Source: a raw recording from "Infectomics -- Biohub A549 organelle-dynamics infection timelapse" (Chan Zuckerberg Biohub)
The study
The archive films live A549 human lung adenocarcinoma cells carrying fluorescent reporters, in 3D over time, uninfected or infected with Zika or dengue virus, pairing light-sheet fluorescence with label-free imaging. With this marker there are 30 dengue and 6 uninfected fields.

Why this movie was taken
It is one of that collection, not chosen for what it shows, and may be uneventful. It is labelled dengue virus, MOI 5, well C3. Row C wells look unlike row D wells whatever their label, so an unrecorded treatment is possible. Left: fluorescence, green = SEC61B (endoplasmic reticulum), magenta = pAL40 (viral infection reporter). From general knowledge, not the record, such sensors are anchored in the endoplasmic reticulum and move into the nucleus once the viral protease cuts them. Right: label-free phase of the same field, one plane. 67 frames, 30 min apart, 3 to 36 h after infection (taking the archive's hours post perturbation as the first frame); 0.227 µm per pixel. Fluorescence is a projection that may not span the cells' whole depth, reduced in size, gamma 0.7, fixed contrast; the brightest parts can saturate. Bleaching, drift and focus are uncorrected. Fields of one well can overlap.

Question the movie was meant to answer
Do the endoplasmic reticulum, the reporter's level and location, and cell shape, number and survival change over this period, and if so when and in which cells?

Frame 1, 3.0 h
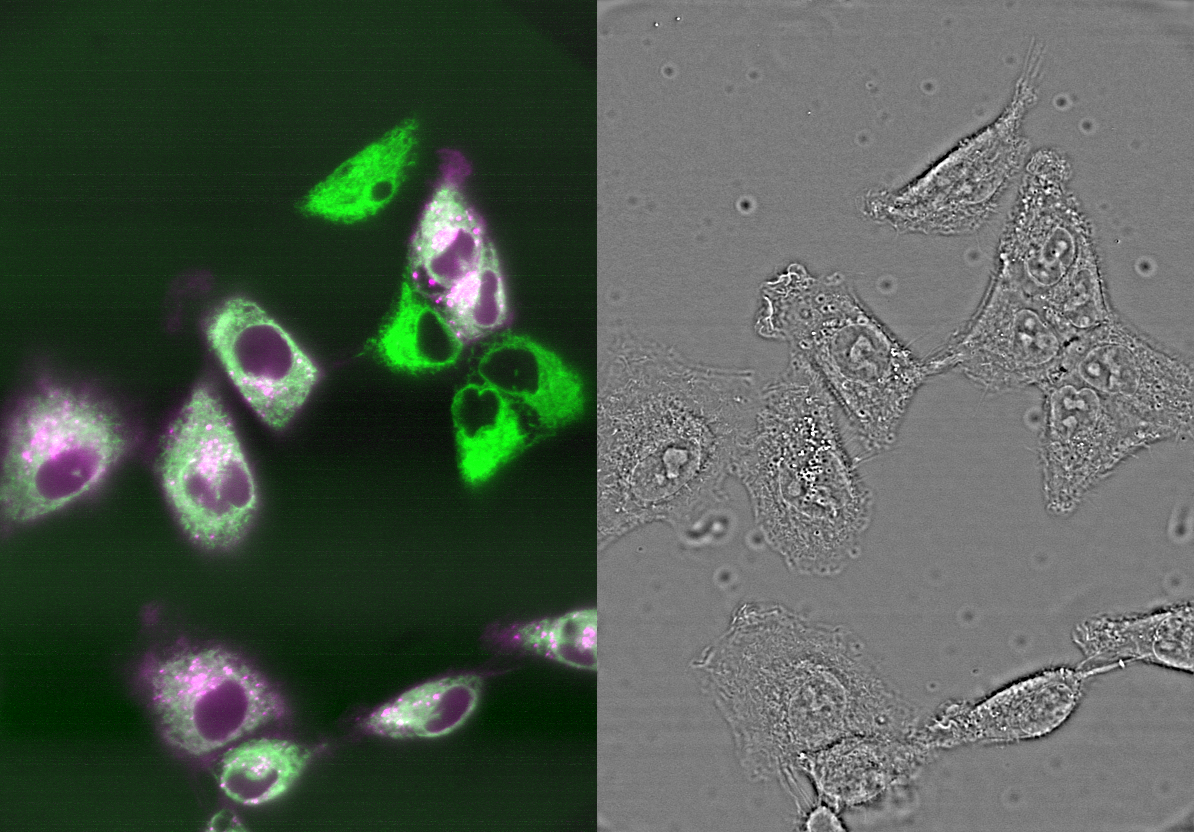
These A549 lung epithelial cells carry SEC61B, a subunit of the channel that threads new proteins into the endoplasmic reticulum (ER), so its signal traces the reticular sheets and tubules and the nuclear envelope. Dengue uses this same membrane: its polyprotein is translated and inserted there, the viral protease cuts it on the cytosolic face, and replication compartments form by remodelling ER membrane. If pAL40 is the usual kind of sensor, protease activity should release it from the ER into the nucleus, giving a cell-by-cell readout of infection.

At 3 h the population is mixed. Four cells, one alone and three in the upper cluster, show bright SEC61B but no evident pAL40, so they probably lack the sensor and cannot report infection. The others carry pAL40 over a dimmer ER, concentrated beside the nucleus and in puncta, perhaps Golgi or lysosomal pools. Their nuclei already hold a faint, even pAL40 signal, weaker than the perinuclear pool. This early it is more likely uncleaved background or out-of-plane signal than protease activity, and it sets the baseline for later change.

The cells look healthy: they are spread and attached, with ruffled edges, thin processes and distinct nucleoli, and the ER forms a continuous network. Nothing yet shows which cells are infected.

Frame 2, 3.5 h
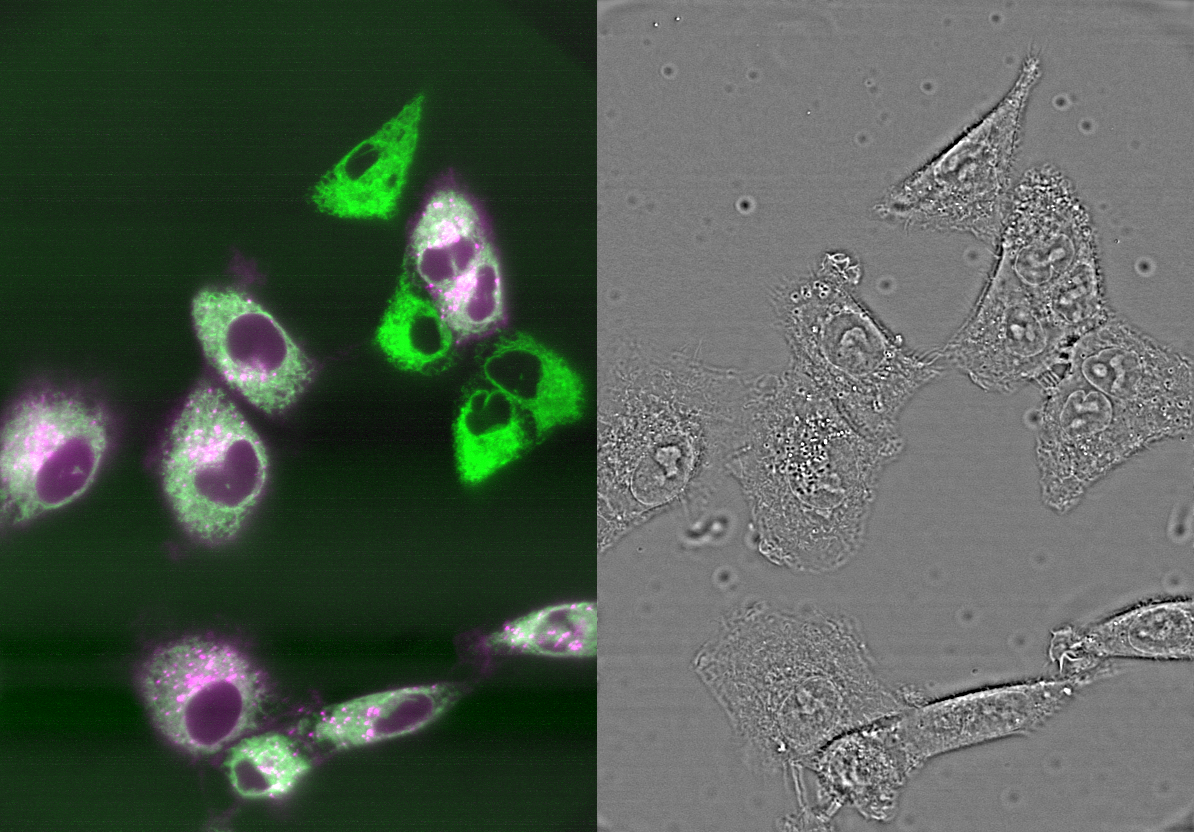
The cells are mainly crawling and remodelling their edges, and the ER is carried along with them. The lone sensor-negative cell broadens from a spindle into a triangle as it shifts toward the upper cluster. The pAL40-positive cell below it pulls in its leading ruffle, while the lower spindle cell lengthens and closes on its small neighbour. SEC61B remains a fine network around intact nuclear envelopes, so this looks like ordinary motility rather than viral ER remodelling.

The pAL40 puncta rearrange within half an hour, as mobile vesicles would. In the cell with the indented nucleus, they still cluster at the notch, a usual place for the Golgi and centrosome. Faint pAL40 also fills ruffles beyond the SEC61B network, so some reporter is probably soluble or at the plasma membrane. A soluble pool could also explain the nuclear baseline, which my first note put down to background or out-of-plane signal. Nuclear pAL40 does not clearly rise, so there is still no evidence of protease activity.

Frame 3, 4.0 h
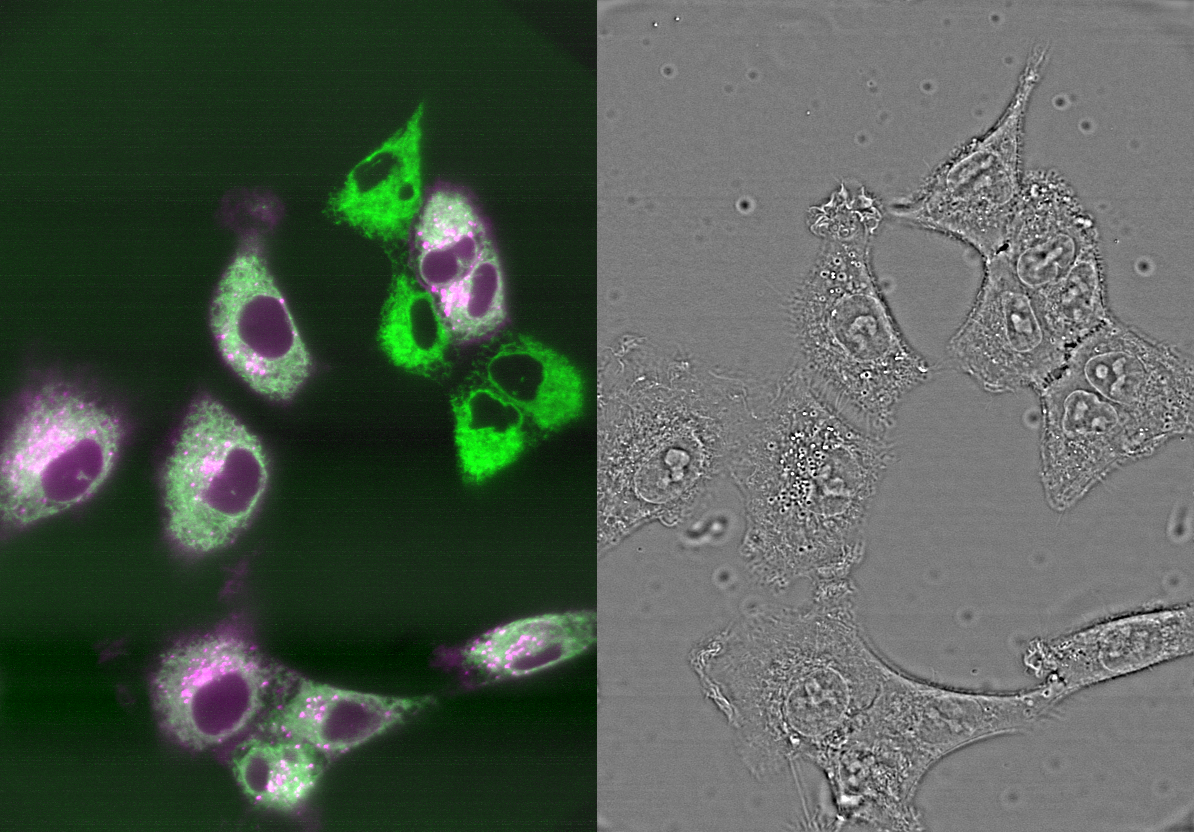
The cells are still migrating and making contacts, with no sign yet of a viral effect. The lone sensor-negative cell has reached the upper cluster, and its ER now reaches almost to its neighbour's. The pAL40-positive cell beside it throws out a large ruffle and moves toward it, lengthening its body and drawing its ER away from the cell behind. Below, the spindle cell shortens and spreads against the large cell, their shared border drawn into a smooth concave arc that suggests tension, while the large cell sends a protrusion up to the cell above.

These new ruffles again contain faint pAL40 but little SEC61B. Actin-rich leading edges usually exclude the ER, so this strengthens the case for some soluble or plasma-membrane reporter. In one sensor-negative cell the deep nuclear fold opens into a shallower notch, probably nuclear deformation or rotation during movement. Nuclear pAL40 stays near baseline, and no cell has died or rounded up.

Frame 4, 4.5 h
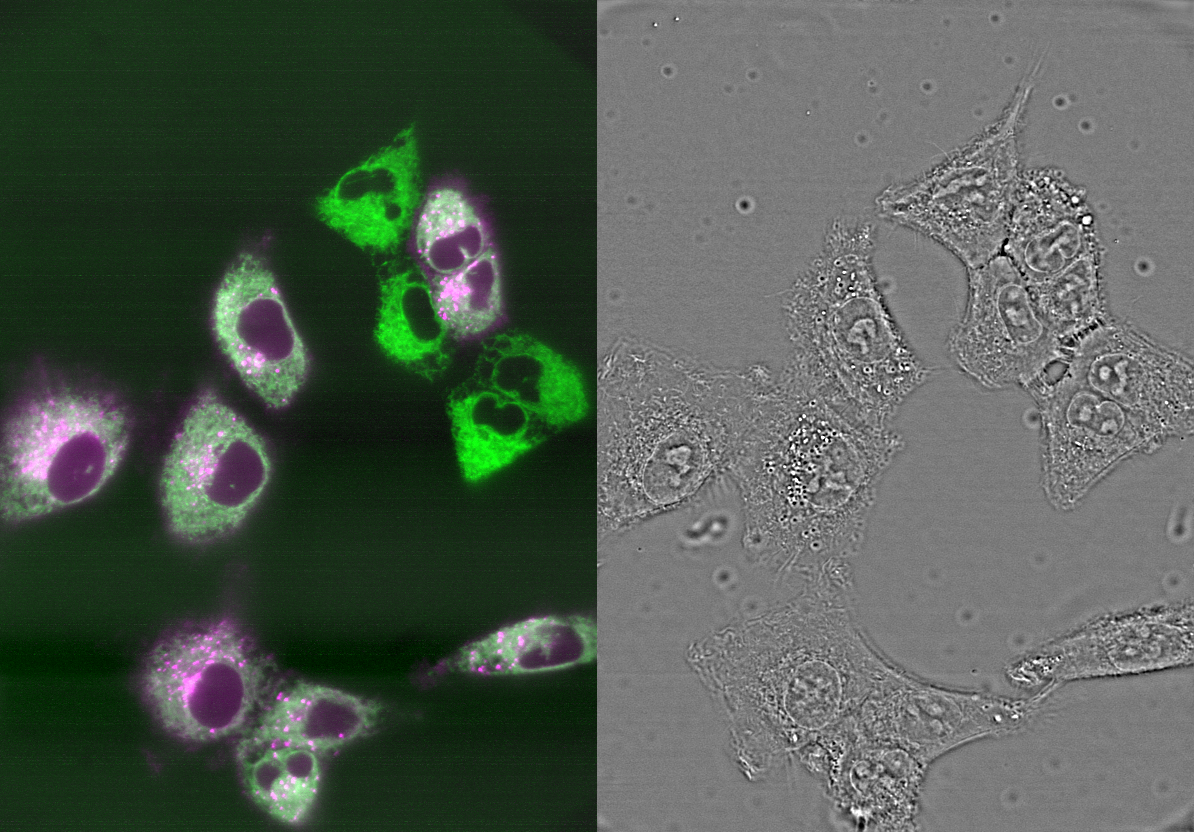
The cells keep testing and remodelling their contacts, still without a readable viral effect. Between the middle sensor-negative cell and the pair below it, the border opens into a small gap crossed by short strands, and fine SEC61B-labelled tubules reach toward it. These look like adhesion tethers stretched as the cells pull against each other, so the junction is under tension but not broken. The pAL40-positive cell facing the cluster loses its large ruffle and the reporter signal in it, leaving a lower, flatter edge: its advance has stalled. The lower spindle cell withdraws its ER from its tip, while the thin contact there persists.

Nuclei bend as well. The uppermost sensor-negative nucleus gains a notch, and the small bottom cell now shows two nuclear profiles split by SEC61B, probably a lobed nucleus that has turned, or two nuclei. Beside the indented nucleus, the compact pAL40 cluster loosens into separate puncta, consistent with vesicle traffic. Nuclear pAL40 has not clearly risen.

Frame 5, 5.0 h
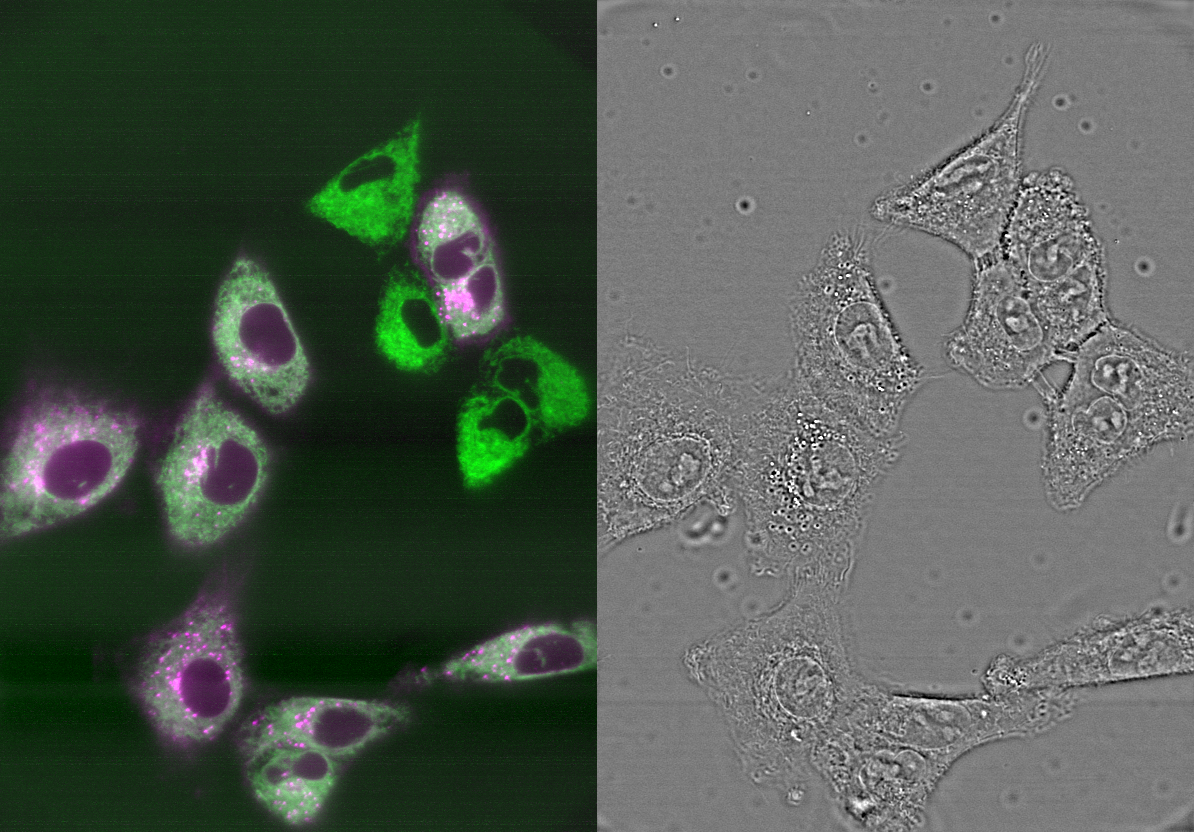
The large lower cell is polarising toward the cell above. Its rounded ER draws into a teardrop behind the protrusion, faint pAL40 extends beyond SEC61B toward the tip, and the perinuclear pAL40 cluster thins as puncta spread up the cell, consistent with vesicle traffic along the new axis. Its ER also pulls away from the spindle cell behind, though phase still shows the cells touching. The spindle cell flattens its arc into a straight, high-contrast edge and extends along the right-hand neighbour, which suggests a taut or thickened margin.

In the upper cluster the gap widens and its strands lengthen, supporting stretched tethers. Another fine strand now links the middle sensor-negative cell to the pAL40-positive cell facing it.

Nuclear shape changes are reversible: the uppermost notch has smoothed out, while the indented nucleus folds into a narrow SEC61B-lined cleft, with pAL40 compact beside it again. Nuclear pAL40 shows no clear rise and the ER remains reticular, so infection is still unreadable.

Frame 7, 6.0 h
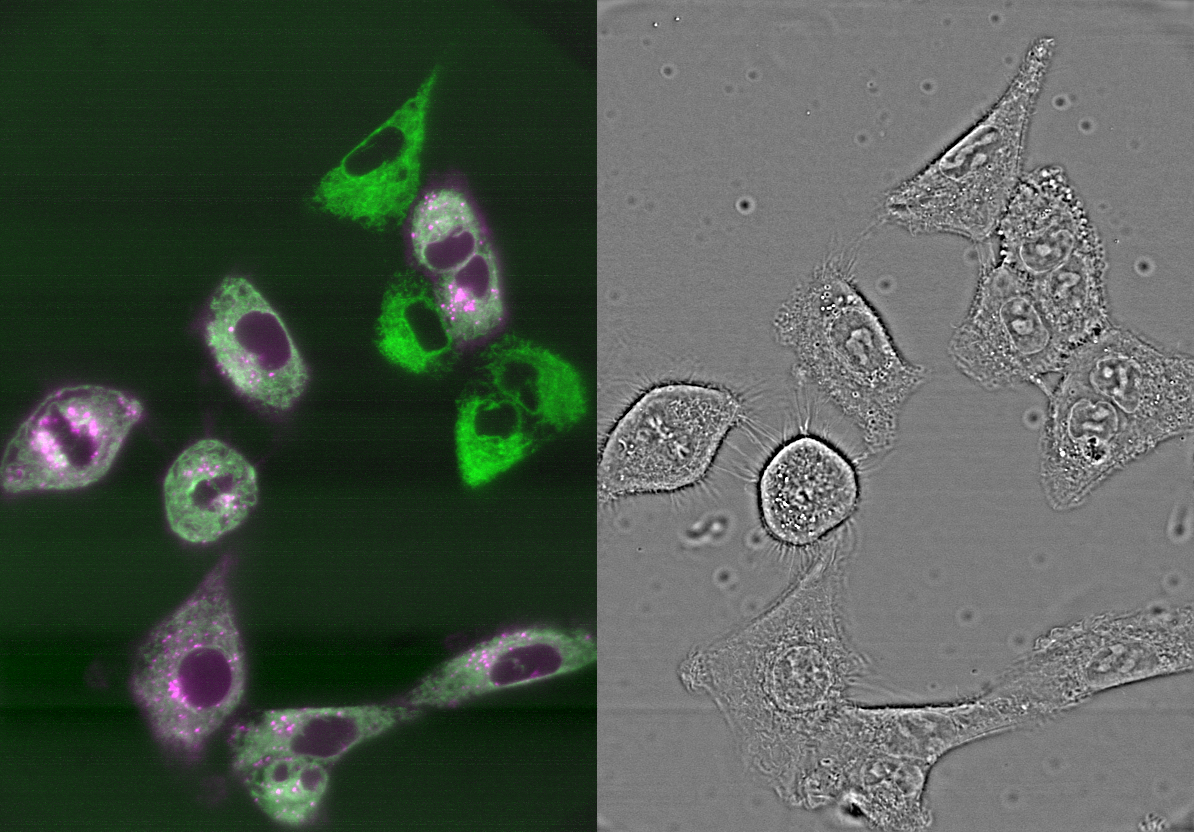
Two neighbouring pAL40-positive cells have entered mitosis, having both been flat and interphase at 5.5 h. The cell at the left edge has lost its nuclear outline: SEC61B is excluded from a dark central band, probably chromosomes gathering at a metaphase plate, and pAL40 puncta collect on either side, as vesicles often do near spindle poles. Its neighbour, the cell with the indented nucleus, has rounded up around a smaller, irregular ER-free centre, so it is probably in prometaphase. Both keep smooth, intact edges and trail fine retraction fibres, which mark their former footprint and argue against death. The SEC61B-lined cleft seen earlier may partly have been prophase folding of the envelope, not just deformation by movement.

Envelope breakdown lets nuclear and cytosolic reporter mix, so pAL40 location cannot report protease activity in these two cells for now. In the upper cluster the tethered gap has nearly closed, showing that contact was recoverable. The other nuclei show no clear pAL40 rise.

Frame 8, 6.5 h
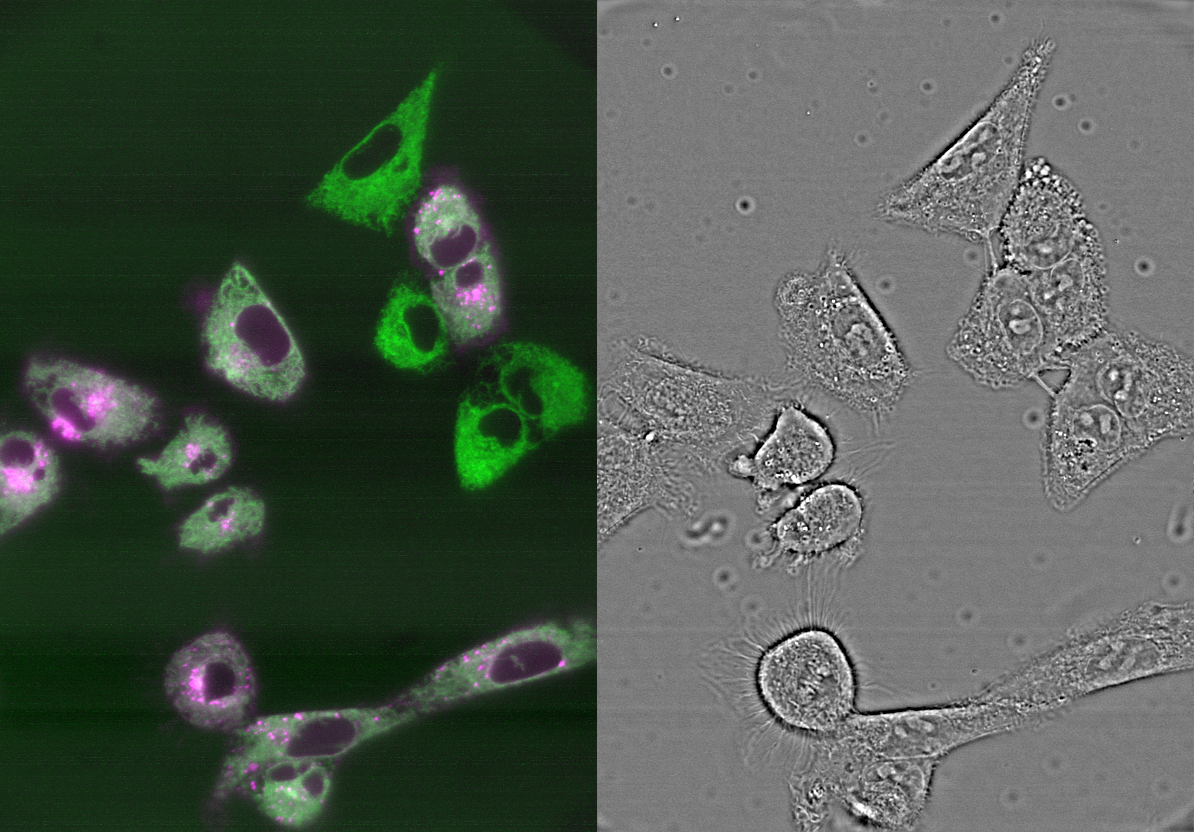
Both mitotic cells have divided, giving four daughters, and a third cell is in early division. The left-edge pair is furthest along: both daughters have flattened and have smooth, ER-bounded nuclei, so their envelopes have largely re-formed. The other pair is still compact, with ruffled or blebbing outer edges and small, irregular ER-free centres, probably telophase chromatin.

Each daughter inherits SEC61B network and pAL40 puncta, which in the left-edge pair gather beside the nuclei, as Golgi or endosomes often do after mitosis. Their new nuclei show no pAL40 enrichment, so there is still no sign of protease activity.

The large lower cell withdraws its protrusion and rounds up on retraction fibres. Its ER-free centre shrinks to less than half the area of its nucleus at 6.0 h, so its envelope has probably broken down and it is in prometaphase or metaphase. That centre is darker in pAL40 than the nucleus was, although the rounded cell is thicker. Chromosomes displacing a soluble nuclear pool would produce this; out-of-plane blur would not, so part of the nuclear baseline is probably real reporter.

Three pAL40-positive cells entering mitosis within about an hour shows the population is still cycling; the clustering may be chance.

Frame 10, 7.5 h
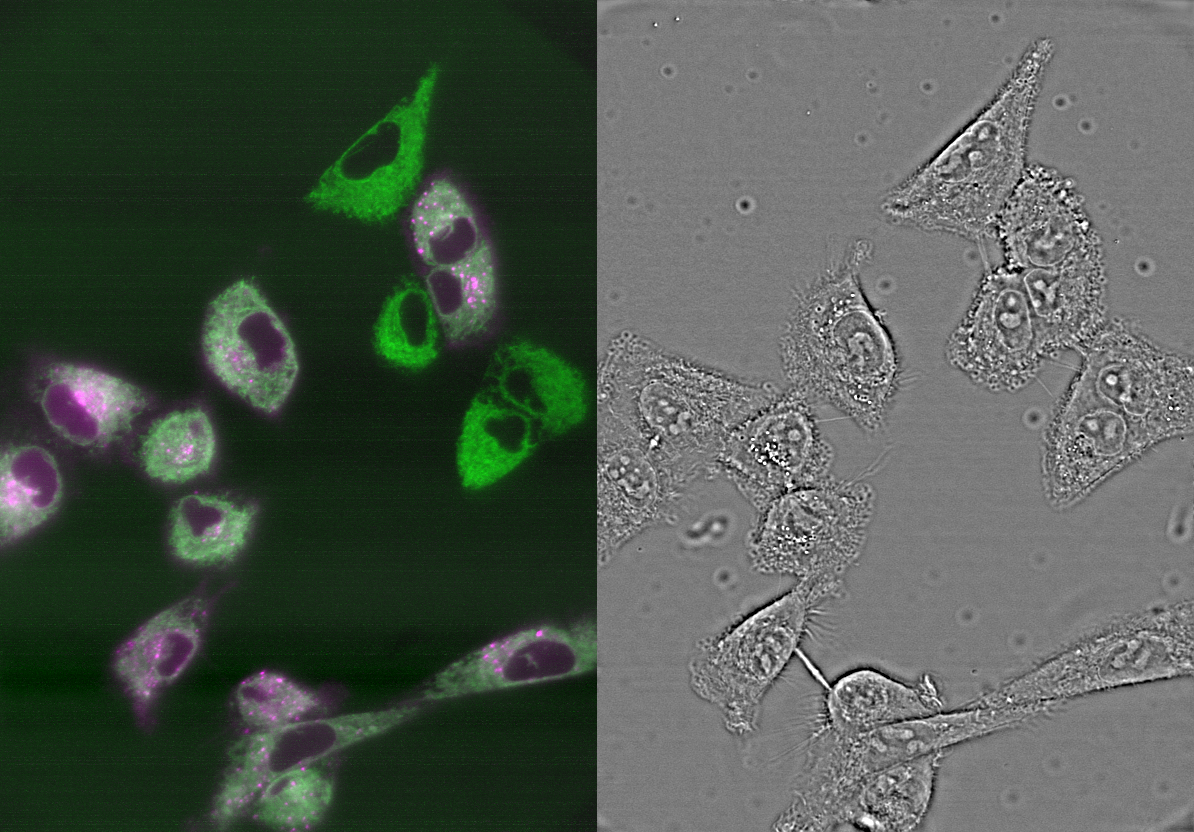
The third mitotic cell has divided, and its daughters are now in late cytokinesis. They separated by 7.0 h, and by 7.5 h they have moved further apart, drawing the phase-bright intercellular bridge into a long, straight strand, so abscission appears incomplete. One daughter flattened first; its sister stayed round, then began spreading with a small ruffle. At 7.0 h pAL40 puncta sat on the bridge-facing side of both nuclei and have since dispersed. Golgi and recycling endosomes often behave this way in late division, though I am guessing at their identity.

The earlier daughters are returning to interphase: they spread, regain nucleoli, and their SEC61B-bounded nuclei enlarge, as import and chromatin decondensation would produce. Nuclear pAL40 rises relative to its surroundings after division: from 0.3-0.5 in the left-edge mother to about 0.8-1.0 in her daughters, and from 0.4 to 0.6 in the first-flattened daughter of the third division. A rise shared by separate families and timed to mitosis fits soluble reporter trapped or re-imported as the envelope re-forms, rather than protease activity.

Meanwhile SEC61B dims even in cells that neither divide nor move far: by 7.0 h the sensor-negative pair has lost over a third of its 3 h signal. Uninfected cells dim too, so bleaching is likelier than ER loss.

